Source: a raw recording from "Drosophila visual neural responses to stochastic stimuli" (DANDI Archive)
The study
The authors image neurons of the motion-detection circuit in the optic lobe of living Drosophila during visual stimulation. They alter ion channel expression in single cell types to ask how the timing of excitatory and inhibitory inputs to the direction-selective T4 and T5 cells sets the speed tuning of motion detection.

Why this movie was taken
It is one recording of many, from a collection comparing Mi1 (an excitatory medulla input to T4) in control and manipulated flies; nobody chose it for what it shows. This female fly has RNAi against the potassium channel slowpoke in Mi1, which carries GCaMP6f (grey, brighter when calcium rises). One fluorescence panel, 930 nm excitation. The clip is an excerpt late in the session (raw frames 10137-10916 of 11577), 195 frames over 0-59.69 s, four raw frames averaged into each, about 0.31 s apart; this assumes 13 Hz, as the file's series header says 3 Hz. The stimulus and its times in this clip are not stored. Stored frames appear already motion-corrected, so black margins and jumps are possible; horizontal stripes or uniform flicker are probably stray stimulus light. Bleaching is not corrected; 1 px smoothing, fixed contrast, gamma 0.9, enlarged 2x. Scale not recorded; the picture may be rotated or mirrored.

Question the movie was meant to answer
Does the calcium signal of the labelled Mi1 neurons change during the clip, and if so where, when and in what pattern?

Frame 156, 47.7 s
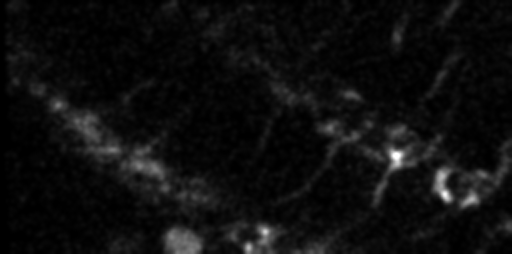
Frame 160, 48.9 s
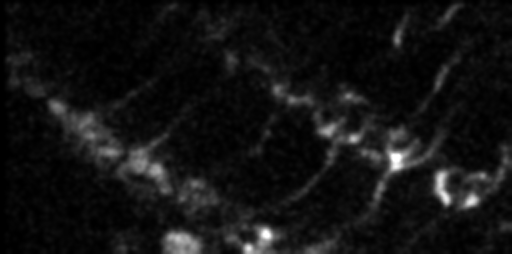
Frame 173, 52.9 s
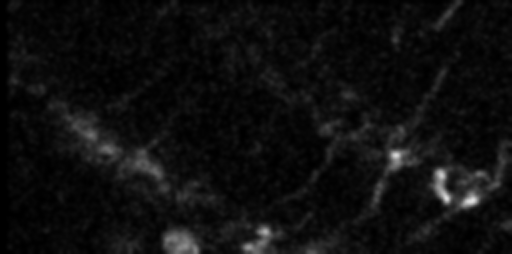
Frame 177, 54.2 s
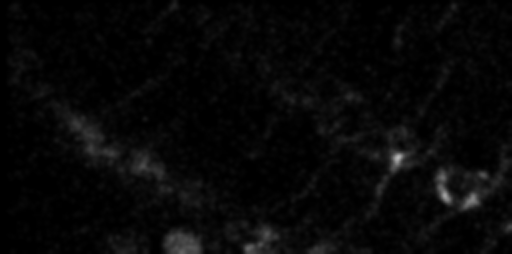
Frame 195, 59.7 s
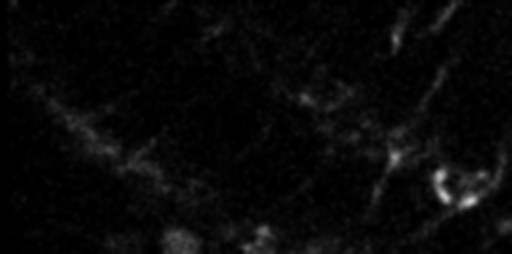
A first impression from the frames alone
Curved profiles brighten strongly as the display goes dark, while the Mi1 arbors stay low. Seen in frames: at 54.2 s the curved profiles are dim along with everything else. At 54.5 s they are clearly brighter, they stay bright at 56.0 and 57.8 s, and by 59.7 s they have partly dimmed. The node, both bands and the presumed soma stay weak. Earlier notes place the drop in stray display light at 54.2 s and report a more than twofold gain by 55.1 s. The loss of stray light would lower the signal, so it cannot cause the gain. Established: Mi1 is an ON cell, so a strong rise at light-off is unexpected. Inference: the profiles may belong to another labelled cell with an OFF or disinhibited response, or to an Mi1 compartment with a different input. It happened once. The flat profile also changes from somewhat triangular at 54.2 s to a smoother outline at 54.5 s, so a small plane shift may contribute.

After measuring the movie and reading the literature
One fly visual cell brightens when screen darkens
In one fly, at the single moment when the screen apparently went dark, one ring-shaped nerve-cell arbor and the fibre beside it grew about one and a half to two times brighter within roughly half a second while most other labelled structures stayed dim; whether darkness caused it is untested.

This is one event in one unit of one fly, and the deciding tests cannot be run: no stimulus log, no repeated dark step, no structural marker. The one other usable dark step, in a para-RNAi fly, went the other way: all 20 sites fell. A control fly's five light-off steps gave only chance results and were insensitive.

Mi1 neurons are known to be excited by light increments; in the nearest paper opened, their calcium returns to baseline at light-off. Here the background light steps up at 52.3 s and collapses at 54.2 s, which I infer to be a bright screen followed by darkness.

What is seen is secure. The ring follows the other labelled arbors through the clip, with correlations of 0.8-0.9. In frame 177 the picture is already dark and the ring is low; in the next two frames it more than doubles, then decays over five seconds. Node, bands and presumed soma change little. Compared with 19 earlier frames when the bands were just as low, the left curve is above its earlier maximum in 12 of 12 frames and the neurite in 8 of 12; the tail and node are in none. The excess forms essentially one piece on the ring, and it survives removal of the image border.

Measurements against a clean local calcium rise are an altered ring pattern (0.966, null minimum 0.983) and a curve/neurite ratio outside its earlier range. They allow a small plane change or an overlapping second cell. Unchanged profile width and the steady node speak against a plane change as the main cause. Some dim sites elsewhere also gained 1.6-1.7x.

Processing is unlikely to have made it. There is no projection and the contrast is fixed. Averaging four raw frames blurs the delay but cannot create a selective twofold gain; motion correction cannot be excluded as a minor contributor. Excerpting matters: the clip stops 5.5 s after the step, so repeats or later spontaneous rises are unseen. The times assume 13 Hz.

The cause is untested. Tight timing favours a response to darkness, about 50%. Spontaneous activity is the main rival; another neurite brightened alone later, although the para-RNAi fly's dark events involved 24-28 of 28 sites rather than single units. The cell may be Mi1 or another labelled cell. Nothing links this to slowpoke. The source paper could not be read; its abstract does not mention it.

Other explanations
1) Spontaneous activity of one unit, coincident with or permitted by darkness: about 35%. For: another neurite brightens alone at about 58.5 s; the para-RNAi fly has three large events in the dark. Against: those events recruit 28, 28 and 24 of 28 sites, so they are not isolated single-unit events, though 22 of 95 dark frames had one or two active sites by a loose threshold; none isolated here in 170 earlier frames.
2) Plane shift or movement: about 10%. For: altered ring pattern (0.966 against at least 0.983), shared jitter up to about 1.6 px. Against: unchanged profile width, node and stem hardly changed.
3) Stray light, gain or scaling: under 2%. Background falls; contrast is fixed.
4) A non-Mi1 labelled OFF cell: about 15%, within the best explanation. Against: earlier agreement with Mi1 arbors; ring-like arbors in the other Mi1 movies.
5) A different local stimulus giving a normal ON response: untestable.

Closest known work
Nearest: PMC13211874 (passages opened): GCaMP6f in Mi1, 5 s full-field ON/OFF flashes; Mi1 rises at light-on and returns to baseline at light-off; fast ON and slow OFF subfield. Same cell type and indicator. Left as new: one unit rising for seconds after a dark step while its neighbours stay low, in a slo-RNAi fly.
PMC6079023 (passages opened): Mi1 hyperpolarizes at light decrease, and optogenetic activation of L1 lowers its calcium; opposite sign.
PMC8371135 (passages opened): Tm9 and CT1 respond positively to OFF; shows a kind of cell that would rise, but not Mi1.
PMC9474608 (not readable): source paper, abstract only.

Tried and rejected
Stray light (background falls; rejected). Focus change (profile width unchanged, but ring pattern altered; not excluded). Regression extrapolation (bands are at the bottom of their earlier range; repeated with 19 matched low frames, the ring result held, the tail did not). Edge artefact in the first map (repeated without a 12 px border; ring held, edge spot small). OFF sensitivity from flicker (no negative lag relation; weak test). Isolated-rise detector on three other movies (0 of 33, 22 and 31 sites, but 0 of 31 here too, so it fails its positive control). Control light-off steps (insensitive). Earlier brief ring bumps near frames 84 and 150: at most 2.8 SD, not repeats.

